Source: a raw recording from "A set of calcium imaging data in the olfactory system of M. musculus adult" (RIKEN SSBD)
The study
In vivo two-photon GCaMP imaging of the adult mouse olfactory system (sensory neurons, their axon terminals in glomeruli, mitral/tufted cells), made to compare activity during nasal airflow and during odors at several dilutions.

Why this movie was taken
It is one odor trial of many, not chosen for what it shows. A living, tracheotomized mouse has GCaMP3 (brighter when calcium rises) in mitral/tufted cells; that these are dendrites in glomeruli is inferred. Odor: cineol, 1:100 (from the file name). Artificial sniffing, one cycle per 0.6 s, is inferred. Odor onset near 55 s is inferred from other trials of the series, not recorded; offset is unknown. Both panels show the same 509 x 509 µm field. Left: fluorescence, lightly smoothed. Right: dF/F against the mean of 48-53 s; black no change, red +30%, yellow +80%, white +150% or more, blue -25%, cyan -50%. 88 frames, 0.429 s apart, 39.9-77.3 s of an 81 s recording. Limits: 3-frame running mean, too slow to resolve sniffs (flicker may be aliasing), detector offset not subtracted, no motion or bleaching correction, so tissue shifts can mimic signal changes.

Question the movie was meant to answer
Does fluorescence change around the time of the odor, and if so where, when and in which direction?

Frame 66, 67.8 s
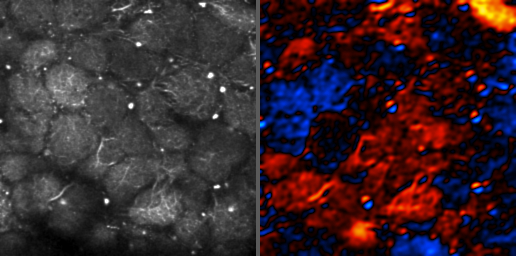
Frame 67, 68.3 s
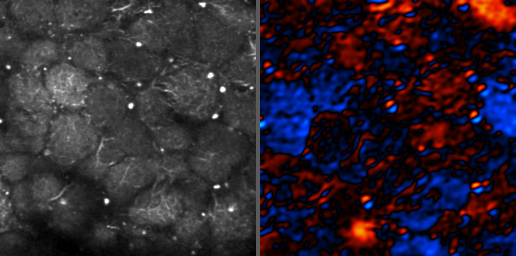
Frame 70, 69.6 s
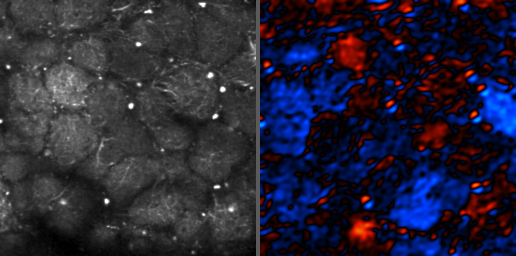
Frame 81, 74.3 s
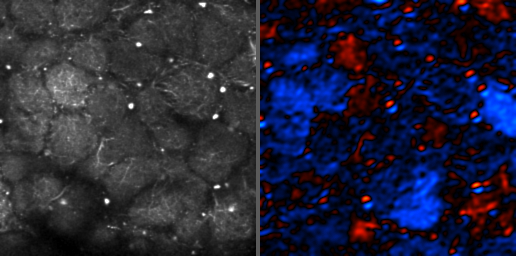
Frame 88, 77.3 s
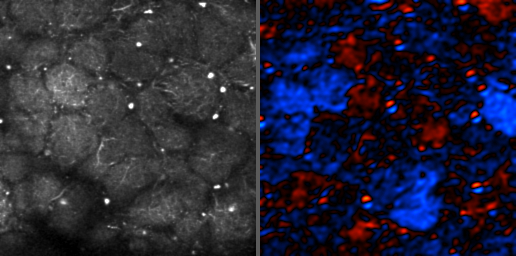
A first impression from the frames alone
A glomerulus silent during odor turns on as excitation collapses and stays raised for about nine seconds. Frames: near reference during odor, about +5% at 67.8 s, +13% at 68.3 s, about +20% by 69.6 s, then a slow fall to about +11%. It fills its outline while the small former responder beside it goes negative. From the notes: both repeat trials share the timing. Inference: release from inhibition by a neighbour, rebound firing, or recovery of its own sensory drive from odor antagonism. Its slow decay resembles the neighbours' slow undershoot in duration, which would fit disinhibition.

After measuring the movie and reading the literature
A glomerulus that brightens when odor ends
In the mouse olfactory bulb, one of 27 glomeruli sampled shows no net change while an odor seems to be present, brightens by about a fifth as other responses collapse, and stays raised to the end of the movie, in 3 of 3 trials.

What cannot be tested comes first. There is no blank trial, no second odor duration, no stimulus record and no image of sensory terminals in this field. That the rise follows odor offset, and why, is therefore inferred.

The mouse apparently breathed cineol from about 55 to 67.5 s, times read from the signal itself. Many glomeruli lit up and then collapsed together. The first reader picked out one small glomerulus that did the opposite, and it is there. With a region drawn from the two repeats and applied to the main movie, fluorescence averaged +0.1% during odor, climbed to about +20% within about four frames, and was still raised when the movie ended. Among 27 sampled glomeruli it is the only one to do this in 3 of 3 trials; two weaker ones pass in 2 of 3 and 1 of 3. The largest step before the odor is 1.8%, against about 25% here, and nothing elsewhere in the field rises by more than 11.4%. Lateral motion, baseline choice and the three-frame averaging cannot produce it. One caution: in the main trial the surrounding tissue dims by 5-8% during odor, so relative to it the target is mildly raised.

The half-rise coincides with the small neighbour's half-fall to within 0.1 s, finer than the 0.43 s frames can separate. Release from inhibition is the simplest account, and an adjacent glomerulus is indeed suppressed during odor in 3 of 3 trials. But that suppressed glomerulus does not rebound; it stays below baseline. The target never clearly dips, although a dim resting signal could hide that. The claimed match with the neighbours' undershoot also fails: the target decays with a time constant of 10-14 s, while the undershoots mostly recover slowly or not at all. I give release about 45%. Receptor-level inhibition with overshoot, a washout response, and an airflow or valve event remain open.

The kind of response is known. Mouse glomerular regions with OFF responses were counted in 2013, 2% of 91 (PMC3578271). The nearest paper, from 2026, imaged mitral/tufted glomeruli and found distinct, persistent OFF patterns, suggesting release of inhibition (PMC13066794). What is left is one clean, repeated example, apparently under artificial sniffing, which matters because sniff bursts can imitate offset responses in awake mice (PMC3610170). The probable source paper could not be read. This is a well-confirmed new case of a known kind, in one field.

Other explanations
1. Sensory-level OFF (about 25%): cineol inhibits receptors driven by airflow, then recovery or overshoot. For: odor inhibition is seen in sensory glomeruli (PMC7335155). Against: simple recovery predicts a dip, then baseline; there is no clear dip and an overshoot of 20-26%. Not excluded: terminals not imaged.
2. Late or low-concentration response as odor washes out (about 15%). For: slow decay. Against: only +2.4 to +3.1% while concentration climbs at onset, though the climb may be too fast to see.
3. Valve, airflow or fixed-time event (about 10%). For: no blank and no stimulus record, and all three trials share timing. Against: nothing similar in size at onset (step there 1.0-2.7%), and 1 of 27 glomeruli does this fully.
4. Motion, focus, bleaching, display, averaging or scattered light (under 3%). Against: lateral shift across the step changes by at most 0.07 px, unregistered trace agrees, sharp outline, rise while neighbours fall. A focus shift was not measured directly; bright spots are near saturation and a weak check.
5. Glia or interneurons rather than mitral/tufted dendrites: not testable; cell type is inferred in the record.
Rivals 1-3, 5 and the main mechanism may combine.

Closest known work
Nearest: PMC13066794 (opened; iScience 2026). Two-photon GCaMP6f imaging of mitral/tufted dendrites in mouse glomeruli. Same: distinct glomerular populations at odor onset and offset, persistent OFF patterns anticorrelated with ON, release of inhibition suggested; cineole in its panel. Differs: 5 s odors in the main design, population statistics; the passages read show no single glomerulus flat during odor. Left as new: one repeated example with its time course, apparently under artificial sniffing.
PMC3578271 (opened): juxtaglomerular neurons and glomerular regions, calcium dyes. Of 91 responding glomerular regions 87% ON, 11% inhibited, 2% OFF; OFF cells followed offset when duration varied; 4 of 7 inhibited cells rebounded. Differs: dye, not mitral/tufted only; 2 s pulses typical.
PMC6397952 (opened): some mitral/tufted cells respond to concentration decrements. Differs: single-cell spike counts, concentration steps.
PMC3610170 (opened): apparent offset responses from sniff bursts in awake mice. Differs: airflow here is thought to be artificial.
PMC8059884 (opened): varied glutamate dynamics on mitral/tufted dendrites; no pure OFF glomerulus in the passages read.
PMC7335155 (opened): odor inhibition and antagonism in sensory neurons; offset not described in the passages read.
PMC11908152 (opened): mitral/tufted glomeruli with varied concentration responses; no passage on offset found.

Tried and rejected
- Lateral motion: shift change at most 0.07 px; unregistered trace agrees.
- Running mean, baseline or excerpt: the three-frame mean can blur the step by about a frame but cannot make a rise lasting over 9 s; three baselines agree. The excerpt does hide the return to baseline.
- Chance: largest pre-odor step 1.8%, against about 25%.
- Glow from the neighbour: the profile falls to about zero between the two, and they change in opposite directions.
- Shared time course with the neighbours' undershoot: not supported.
- A specific inhibiting neighbour: no consistent pre-odor correlation.
- Rebound as a general rule: the glomerulus suppressed in 3 of 3 trials does not rebound.
- Strict uniqueness: two weaker glomeruli pass in 2 of 3 and 1 of 3 trials.
- Another odor's file: not available.

